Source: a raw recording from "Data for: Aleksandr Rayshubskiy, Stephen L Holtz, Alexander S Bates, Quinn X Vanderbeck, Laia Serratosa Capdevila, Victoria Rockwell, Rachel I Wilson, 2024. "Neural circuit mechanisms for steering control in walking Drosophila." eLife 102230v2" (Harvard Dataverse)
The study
The deposit holds 177 volumetric two-photon trials of the Drosophila central complex, from four experimental and four control flies. File labels suggest GCaMP6f in E-PG compass neurons, with pump puffs (presumably ATP) meant to activate P-EN1 neurons through the ATP-gated channel P2X2; controls appear to lack the P-EN1 driver. All of this is inferred.

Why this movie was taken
It is one trial (trial 6) of experimental fly 22, not selected for its content and possibly uneventful. Top: green is channel 1 (inferred GCaMP6f, brighter when calcium rises); magenta is the red detector, source unknown. Bottom: green dF/F of the same field, black-red-yellow-white for 0 to 1.4, relative to each pixel's 20th percentile. 250 frames, 0.2421 s each, 0 to 60.5 s. Inferred puffs at 2.1, 24.3, 33.3, 41.7 and 51.7 s; substance, dose and site are not recorded. Each frame averages 3 volumes of 16 planes (nominal step 5 µm), so depths overlap. Spatially smoothed, no motion correction: brain movement can change dF/F, and noise can mottle it. Neuropil unnamed (possibly the ellipsoid body seen obliquely); orientation and scale unknown. Walking is not shown.

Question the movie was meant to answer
Does the green signal change over the trial, where and when, and does any change bear a relation to the puff times?

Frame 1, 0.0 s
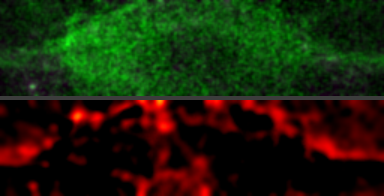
The neuropil here is probably the ellipsoid body, where E-PG compass neurons inferred to carry GCaMP6f weave their arbors into a ring. The raw signal fits this, forming a broad arch around a dimmer core, with thin extensions on both flanks, though the identification is uncertain. In other work, E-PG neurons hold one local bump of activity that encodes heading: recurrent excitation sustains it, and broad inhibition keeps it single. P-EN1 neurons receive heading and turning signals in the protocerebral bridge and project back to the ellipsoid body with an offset, so their activity pushes the bump around the ring as the fly turns. Here, ATP puffs would open P2X2 channels in P-EN1 neurons, testing whether driving them moves or reshapes E-PG activity.

About 2 s before the first inferred puff, the E-PG arbors show no clear single bump. The flank with the brightest raw signal is mostly low in dF/F, so its brightness probably reflects dense arbors or strong expression more than calcium above baseline. Raised dF/F is scattered in patches along the neuropil's upper margin, its core and the lateral extensions. Some patches could be modest activity, but those tracing edges could equally come from a slightly displaced brain.

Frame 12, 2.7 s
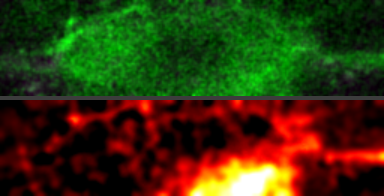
The E-PG population now holds one strong bump, and its position changes around the time of the first inferred puff. A local calcium rise had already formed by 1.0 s near the lower edge, on the side of the brighter flank, so bump formation did not need the puff. It faded through 1.7 s. By 2.2 s weaker activity spanned the lower middle, and by 2.7 s, about 0.6 s after the puff, a larger bump filled the lower part of the opposite flank. The raw GCaMP signal brightens there too, inside the neuropil, so edge displacement is a poor explanation.

Activity passing through the middle suggests the bump travelled along the ring, with inhibition probably silencing the side it left. ATP-driven P-EN1 neurons could have pushed it there through their offset projections. A spontaneous turn could do the same, and the earlier bump shows the network was already active. One puff cannot separate these.

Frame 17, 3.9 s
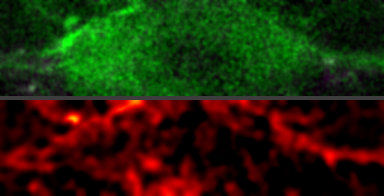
The E-PG bump on the far flank collapses, with no comparably strong bump appearing elsewhere in view. It holds near full strength through 2.9 s, loses much of its dF/F by 3.2 s and is only a weak, diffuse band by 3.4 s. GCaMP6f decays over a few tenths of a second, so E-PG firing there probably dropped sharply just after 2.9 s. By 3.6 to 3.9 s a faint remnant sits in the lower middle, back toward the brighter flank, whose own dF/F rises only slightly.

The bump was thus strong for well under a second and gone about 1.3 s after the puff. A brief P-EN1 drive that faded as ATP cleared would fit, as would a spontaneous turn or the weaker bump seen elsewhere when flies stop walking. Because it lay against the lower border, it may also have moved into arbors outside the field. The signal along the upper margin and lateral extensions outlasts the bump, suggesting that much of it is separate from the compass activity.

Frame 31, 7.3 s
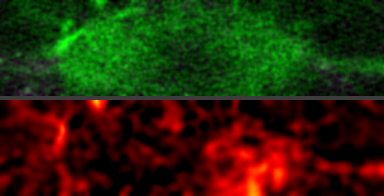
The E-PG network rebuilds activity on the far flank, where the previous bump collapsed, but slowly and at less than half its former strength, with no inferred puff in this interval. Weak activity returns low in that flank at about 4.1 s, then climbs through 6.1 s. By 6.8 s calcium has risen across much of the flank, and a moderate bump peaks low in the flank at 7.0 s and persists at 7.3 s.

This phase comes nearly 5 s after the puff, so direct ATP drive is an unlikely cause unless ATP lingered. Recurrent excitation probably amplified a weak remnant, perhaps as the fly moved or turned back to a similar heading. The network can thus hold activity here without a fresh puff, but a ramp of about 3 s is unlike the surge within about half a second of the puff, so the two need not share a cause.

At 7.0 to 7.3 s the bright strand on the other flank shifts and a new spot enters at the upper border, so the brain moved slightly. That could change the bump's apparent outline, but the rise began well before it.

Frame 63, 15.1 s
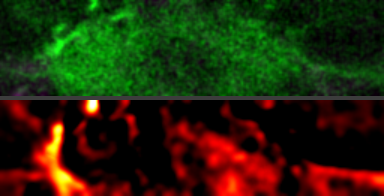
The E-PG population holds a weak to moderate bump on the far flank throughout this interval, with no inferred puff, so ordinary inputs or the network itself maintain it rather than fresh ATP. Allowing for brain movement, calcium there eases from its level at 7.3 s to roughly half by 13 to 14 s and then recovers a little, never jumping to the other flank. Recurrent excitation holding a fairly steady heading would fit.

The brain also begins to move rhythmically. Six brief displacements, at 8.5, 10.0, 11.4, 12.6, 13.8 and 15.1 s, shift the whole neuropil outward and down for about half a second each, every 1.2 to 1.5 s. A repeated body action such as proboscis extension or swallowing is a possible cause, which the movie cannot show. The outer edge of the brighter flank, the upper spot and the far lateral extension flare with each displacement, so their intense dF/F is movement, not a second bump. The far-flank bump also appears to surge and shift toward the core each time; once the shift is allowed for, its strength no longer follows the movement, so these surges are mostly not changes in firing.

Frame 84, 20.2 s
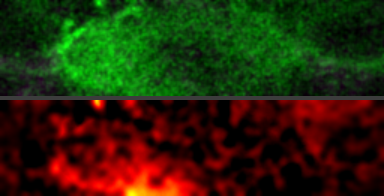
The E-PG bump leaves the far flank and travels through the lower middle toward the brighter flank, about 4 s before the next inferred puff. Fluctuating activity holds on the far flank through 18.5 s, when calcium also begins rising along the lower middle. By 19.4 s the far flank is near baseline and the lower middle holds the bump. By 20.2 s it is stronger and extends along the brighter flank's lower edge, where raw GCaMP also brightens.

This looks like spontaneous bump movement, probably a turn conveyed by P-EN input, with inhibition silencing the trailing side. Shifts along the lower ring therefore need no puff, although this one takes more than 1 s, whereas the shift in the other direction around the first puff took about half a second.

The rhythmic brain movements continue until about 18.7 s and stop as the bump leaves, so a change in behavior may accompany both. At 16.0 s, between two of them, the edge signal was weak while the bump stayed on the far flank, so displacement alone does not explain the relocation.

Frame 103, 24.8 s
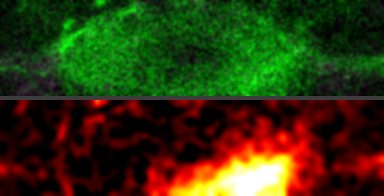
The E-PG population ignites a strong bump on the far flank within about 0.5 s of the second inferred puff. Beforehand the network was winding down: the bump spread across the brighter flank at 20.9 s, shrank to a small patch at the lower middle by 22.4 s, then fell near baseline. Only faint, diffuse far-flank activity appeared at 23.3 s, and no clear bump remained at 24.1 s. Calcium is already rising along the lower middle and low far flank at 24.5 s, and by 24.8 s dF/F in the far flank exceeds the display maximum, with a tail into the lower middle.

Raw GCaMP brightens too, while the other flank's strand barely shifts, so calcium is a better explanation than displacement. ATP-excited P-EN1 neurons probably drove E-PG partners there, with recurrent excitation amplifying the response; activating P-EN neurons reliably raises E-PG calcium in isolated brains [PMC5440168]. Because no visible bump preceded it, this looks more like ignition than a push along the ring.

The match to the first puff's site and delay strengthens the causal link. Activity on this flank between the puffs was less than half as strong, but a startle response or another puff artifact could still contribute.

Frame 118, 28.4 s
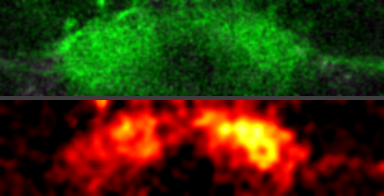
The E-PG response to the second puff loses most of its strength within about 1 s, but activity stays on the same flank for another 2 s before climbing the ring. At 25.3 s calcium has fallen from its peak and the bump stretches along the lower middle. By 25.7 s the far-flank signal is about a third of its peak; it rebounds slightly near 26.1 s, while the lower middle fades, and a modest far-flank bump lasts through 27.7 s. The fast phase fits a P-EN1 drive ending as ATP clears. The slower tail could be lingering ATP, or recurrent excitation holding the imposed position.

From 27.9 s the activity moves up the far flank, and by 28.4 s it is high in both flanks, strongest on the far one, with moderate signal over the arch between them and a quiet core and lower middle. Raw GCaMP brightens in both flanks. This could be one broad bump spanning the upper ring, with inhibition keeping the lower side quiet, possibly as the fly resumed walking or turned. It is too late to be a direct response to the puff, but it grows out of activity the puff left behind.

The brain shifts briefly at 27.9 to 28.2 s and is back in place by 28.4 s, so displacement does not explain the two-sided brightening.

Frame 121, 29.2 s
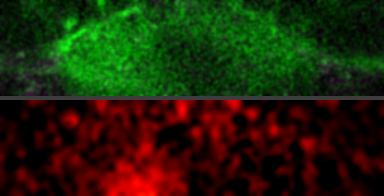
The E-PG population concentrates its two-sided activity high in the far flank, then loses it on both sides within half a second. By 28.7 s calcium in the far flank exceeds the display maximum, while the near flank falls only slightly and the arch between them stays moderately active, so this looks more like one broad bump with its peak on the far side than like one side silencing the other. Both flanks then lose half or more of their signal by 28.9 s, and at 29.2 s they are near baseline, when a modest patch appears in the lower middle, toward the brighter flank. With no clear travelling bump between them, the network may have jumped, or one bump died and a weaker one formed, perhaps during a fast turn.

The drop is faster than the GCaMP6f decay of about 0.6 s used elsewhere for fly compass recordings [PMC5440168], so firing probably stopped abruptly. The brain stays in place through it, so a depth change is not needed to explain the loss.

This peak, 4.4 s after the puff, shows that intense far-flank activity and rapid collapse need no immediate ATP drive, although it lies higher in the flank than the site that brightened just after the puff. Activity also returned to this flank nearly 5 s after the first puff; two cases cannot distinguish a delayed effect from chance.

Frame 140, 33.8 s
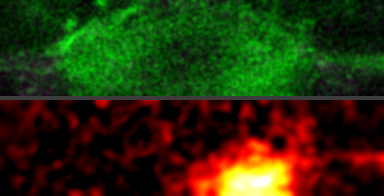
The E-PG population again ignites a strong bump low in the far flank, about 0.5 s after the third inferred puff. Beforehand the network was quiet: weak activity spread up the brighter flank at 29.9 s, lost its shape by 30.6 s, returned faintly at 32.3 s and left no clear bump by 33.0 s. At 33.8 s calcium in the far flank is near the top of the display range and raw GCaMP brightens there, while the near-flank strand hardly moves, so displacement is an unlikely cause.

Three puffs have now been followed by activity at the same site within about 0.4 to 0.6 s, twice from near silence, which makes the causal link considerably stronger. The fixed site suggests that ATP excites a local group of P-EN1 neurons whose E-PG targets lie there, starting a bump wherever the previous one was. Activity low in this flank at other times has been less than half as strong, so chance coincidence is a poor explanation, but a startle-evoked response remains possible without control flies.

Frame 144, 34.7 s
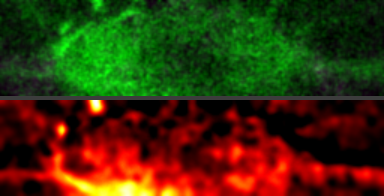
The E-PG population loses its far-flank bump about 1.0 to 1.2 s after the third puff, and activity probably shifts to the brighter flank. Far-flank calcium peaks near 34.0 s, stays strong at 34.3 s with its core slightly nearer the middle, then drops sharply by 34.5 s. By 34.7 s dF/F is high along the brighter flank's lower side and moderate within it, where raw GCaMP also brightens, while weaker activity remains on the far flank. As ATP drive wanes, the compass may be returning to its own heading input, with inhibition suppressing the puff-evoked site; a turn could do the same.

The brain also moves at 34.5 s: border spots appear and the lateral extensions shift with the lower edge. That thin edge signal is therefore partly displacement, and the far-flank drop, nearly too fast for GCaMP6f decay, may be exaggerated. The spreading interior rise by 34.7 s is better evidence for real activity.

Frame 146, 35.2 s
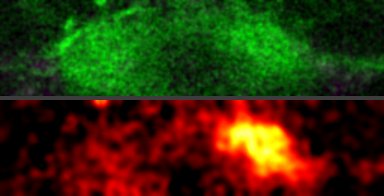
The E-PG population restores its dominant bump to the far flank within about half a second, but higher in that flank than the site active just after the third puff. At 35.0 s both flanks carry moderate calcium, the near one and the lower middle fading and the far one rising. By 35.2 s the far flank is near the top of the display range and the near flank is weak. Raw GCaMP brightens in the same upper patch while the near-flank strand returns to its usual place, so firing explains this better than displacement.

The far flank never went silent: moderate activity stayed low in it while the near flank was active, and the new bump seems to grow from that remnant by climbing the flank. The upper arch stays weak, so passage from the near flank over the top is unlikely. At 1.9 s after the puff and at a different site, direct P-EN1 drive seems unlikely; a turn carrying the bump upward, or network rebound, could explain it.

My suggestion that the compass was returning to its own heading on the brighter flank now looks weak: that activity was brief, and its edge signal faded along with the border spots.

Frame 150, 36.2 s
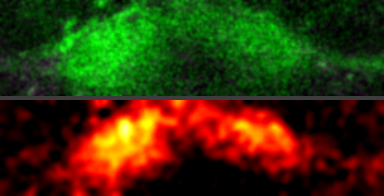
The E-PG population shifts its strongest activity from the far flank to the near, brighter flank over about half a second, without fully silencing the side it leaves. Far-flank calcium is still strong at 35.5 s, when the near flank begins to rise. Both are active at 35.7 s, and by 36.0 s the near flank dominates. By 36.2 s it has broadened, and the far flank has partly regained signal, so ongoing firing probably contributes there as well as slow GCaMP6f decay.

Moderate activity bridges the upper arch while the core and lower middle fall to baseline. The bump may therefore have crossed or widened over the top of the ring, perhaps during a turn, but no distinct peak passes through the arch, so a handover between two sites is equally possible. Raw GCaMP brightens within the near flank, arguing against edge displacement alone.

Nearly 3 s after the third puff, direct ATP drive is unlikely. This prolonged coactivity resembles that at 28.4 s and does not fit a simple contest in which one site silences the other.

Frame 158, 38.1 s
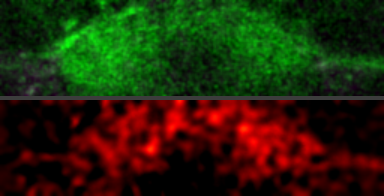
The E-PG population winds down over about 2 s without handing its activity to another site. The near flank stays strong through 36.4 s, then loses much of its calcium by 36.9 s. A moderate band across both flanks and the upper arch lingers through 37.4 s, thins on the near flank by 37.9 s, and by 38.1 s is weak and patchy, slightly stronger on the far flank. Raw GCaMP dims within the near flank while its strand stays nearly in place, so reduced firing is likelier than displacement.

After the first drop, this decline is slower than GCaMP6f decay, so firing probably waned gradually, unlike the abrupt loss at 28.9 s. Weakening excitatory drive as the fly slowed would fit, though walking is unseen. ATP clearance seems unlikely this late after the puff.

The continuous band, with the lower middle still at baseline, now favours one broad upper-ring bump over the two-site handover I considered equally possible, although overlapping depths could blur two sites together.

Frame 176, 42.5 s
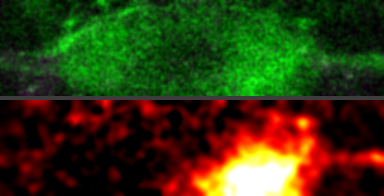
The E-PG population falls silent, then ignites another strong bump low in the far flank just after the fourth inferred puff. The upper-ring band is gone by 38.9 s, and apart from a faint, diffuse return at 40.3 s the network stays near baseline through 41.8 s, about when the puff arrives. By 42.5 s far-flank calcium exceeds the display maximum over a wide area and raw GCaMP brightens with it. A spot on that flank's outer edge and the lateral extension also brighten while the rest of the brain stays in place, so they may share the calcium rise. E-PG axons leave the ellipsoid body for the gall [PMC5440168], and these could be such processes, though the movie does not identify them.

All four puffs have now been followed by activity at this site within 0.8 s, three times from near silence. That strengthens the case that ATP-driven P-EN1 neurons excite a fixed set of E-PG partners. The near flank's lower part darkens, as it did after the earlier puffs, perhaps through broad inhibition. A startle that restarts walking could also rouse a quiet compass, though it less readily explains the repeated site.

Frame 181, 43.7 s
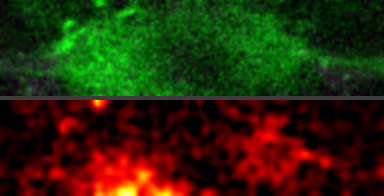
The E-PG population carries its puff-evoked bump up the far flank as it weakens, then shifts its strongest activity to the lower part of the near, brighter flank. Calcium at the low site falls steadily after 42.5 s, as expected if ATP drive is waning. From 43.2 s the upper part of the flank brightens, and at 43.5 s, 1.8 s after the puff, a compact bump sits at mid-flank, with no silent gap between. A turn or network rebound could carry it upward.

The brain also moves at 43.2 to 43.5 s: border spots and a bright outer edge on the near flank appear. The spots and far lateral extension shift downward while the bump shifts upward, so simple in-plane displacement cannot explain the bump's move, though a depth change could contribute.

By 43.7 s the far flank is weak, and raw GCaMP brightens inside the near flank and lower middle. Brief near-flank activity, with brain movement, also came just over 1 s after the third puff, so the fly may make a similar movement after each. The one-frame drop outpaces typical GCaMP6f decay, and the brain returning to its place may exaggerate its abruptness.

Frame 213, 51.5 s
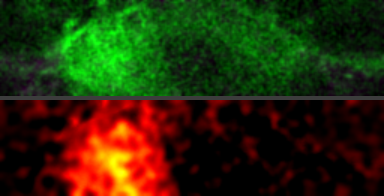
The E-PG population builds a bump across the near, brighter flank, lets it spread over the arch and fade, then after a quiet spell sends a new bump around the lower ring to the same flank just before the fifth inferred puff. By 44.9 s calcium has spread up from the lower near flank through most of its interior, while the far flank is near baseline. That supports the 43.7 s handover as real. Between 45.2 and 45.9 s the near flank weakens as a faint band extends over the upper arch into the far flank, and no bump is visible at 47.6 s.

At 48.8 to 49.1 s weak activity appears low in the far flank. It spreads along the lower middle by 49.3 s, peaks there at 49.6 to 49.8 s and enters the near flank by 50.1 s, which is strong by 51.5 s, about 0.2 s before the puff. The brain is briefly displaced at 49.1 s but stays in place afterward, while raw GCaMP brightens inside the near flank, so firing is likelier than displacement. This looks like a spontaneous turn moving the bump, with recurrent excitation strengthening it.

This puff therefore meets an established bump opposite the usual puff-evoked site, a stronger test of whether P-EN1 drive can override ongoing compass activity.

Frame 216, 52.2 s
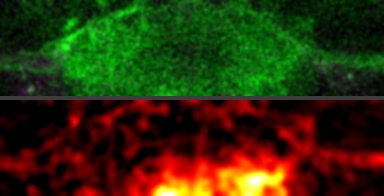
The fifth puff is followed by E-PG activity leaving the near flank for the usual low far-flank site, even though a strong bump was already established. The near flank is still active at 51.8 s, about when the puff arrives. By 52.0 s it has weakened, with moderate calcium reaching along its lower edge toward the lower middle. By 52.2 s it is near baseline, while strong activity spans the lower middle and low far flank, peaking in the latter.

ATP-driven P-EN1 neurons probably overrode the ongoing heading signal, with inhibition silencing the old site. The intermediate pattern suggests passage through the lower ring, so my ignition account need not cover every puff; an offset push or a new bump drawing activity across both fit.

Raw GCaMP brightens at the new site and dims in the near flank while the brain hardly moves, so displacement does not explain the switch. Five matches in five strengthen the puff link, but a startle turn remains possible.

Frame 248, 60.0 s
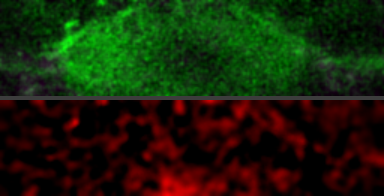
The E-PG population loses most of its response to the fifth puff but keeps a weak bump at or near the same site for several seconds. By 53.5 s, 1.8 s after the puff, calcium is moderate along the low far flank. It is faint at 54.9 s, partly recovers at 56.1 s and leans toward the lower middle by 57.3 s. The earlier near-flank bump does not reappear in these frames, so P-EN1 drive may have reset the compass, with recurrent excitation holding the new position; a real turn could do the same.

By 58.8 s a moderate bump spans the lower near flank and lower middle, with the far flank near baseline. Raw GCaMP brightens inside the near flank, so the border spot's displacement alone is a poor explanation. At 7 s after the puff, this is probably ordinary heading input. By 60.0 s only a weak lower-middle remnant remains.

Across the trial, strong low far-flank activity followed all five puffs within 0.8 s. Activity there at other times, including the tails of these responses, stayed below about half that strength, so the puff link is tight, though what the puff does still needs control flies.

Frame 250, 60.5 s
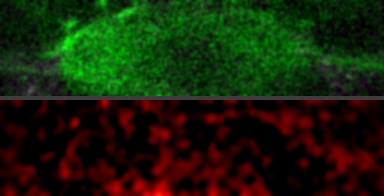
The E-PG population ends the trial nearly quiet, with no clear change over this last half second. The weak lower-middle remnant thins at 60.3 s and is still faintly present at 60.5 s. Its small shift toward the near flank is no larger than the flicker between frames, so it is not evidence that the bump moved. Patches elsewhere are equally weak and rearrange from frame to frame, as noise would, and raw GCaMP shows no new local brightening in either flank.

At 8.8 s after the fifth puff, this resembles the lulls before the second, third and fourth puffs, so the network probably drops into low activity by itself, perhaps when the fly stands still. Quiet here means near each pixel's own baseline, so a low level of steady E-PG firing, or a bump too weak to see, could still be holding a heading.

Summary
E-PG neurons probably form the ring seen here. In other work, recurrent excitation sustains one heading bump, inhibition keeps it single, and P-EN neurons, which excite E-PG neurons, move it [PMC5440168]. Here calcium activity repeatedly formed, moved and faded. A bump filled the low far flank at 2.7 s, after the first inferred puff, and collapsed by 3.4 s. Weaker activity climbed there over 3 s without a puff, persisted while the brain jerked rhythmically every 1.2 to 1.5 s (8.5 to 18.7 s), and moved through the lower middle toward the brighter near flank by 20.2 s. After quiet periods, the low far flank ignited at 24.8, 33.8 and 42.5 s, just after puffs two to four. Each response lost most of its strength within 1 to 2 s, and the activity then climbed the far flank, with a modest tail lasting about 3 s first after puff two. A spontaneous bump travelled from the low far flank to the near flank between 49 and 51.5 s; by 52.2 s, after the fifth puff, activity was back on the far flank. The network was nearly quiet at 60.5 s. Brain movement explains most edge and upper-spot signals, but not the puff responses.

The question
Yes for timing. Low far-flank calcium rose in the first 0.5 s after all five puffs and peaked within about 0.8 s (2.7, 24.8, 33.8, 42.5 and 52.2 s), from near silence at puffs two to four and replacing a near-flank bump at the fifth. With movement allowed for, activity at this site outside the first 1.7 s after a puff never exceeded about half the evoked peaks, and the brain moved little during the responses. Another trial of the same fly repeats the response at the same site after the four puffs measured in full, and another experimental fly answers all four of its puffs at one site. Two control trials (two flies, 15 puffs analyzed), whose E-PG neurons were spontaneously active, show no puff-locked response. This favours P-EN1 drive over startle or mechanical artifact. ATP, puff site and dose are unrecorded, walking is unseen and few trials were compared, so the mechanism remains inferred.

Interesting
1. The evoked site was the same whether the network was quiet or held a bump opposite. ATP may recruit a fixed P-EN1 subset, setting position rather than adding a constant rotation. High confidence in the pattern, low in the mechanism. Test: move the pipette to the other side of the bridge, vary the starting bump position, and image P-EN1 neurons.

2. After puffs three and four, the brain jerked 1.2 to 1.5 s later, near-flank activity appeared briefly, and far-flank activity climbed to a higher site (35.2, 43.5 s). Isolated jerks at 27.9, 49.1 and 57.0 s also came as the bump began to move. A behavior such as a turn could cause both. Low to moderate confidence; the rhythmic jerks before 18.7 s moved no bump. Test: film the fly and align jerks, turns and bump position.

3. Both flanks and the arch between them were active together at 28.4 to 28.7 s and 36.0 to 38.1 s while the lower middle stayed low, and faded together. One broad upper-ring bump fits better than two competing ones. Moderate confidence. Test: motion-corrected, depth-resolved imaging, with inhibitory Δ7 neurons silenced.

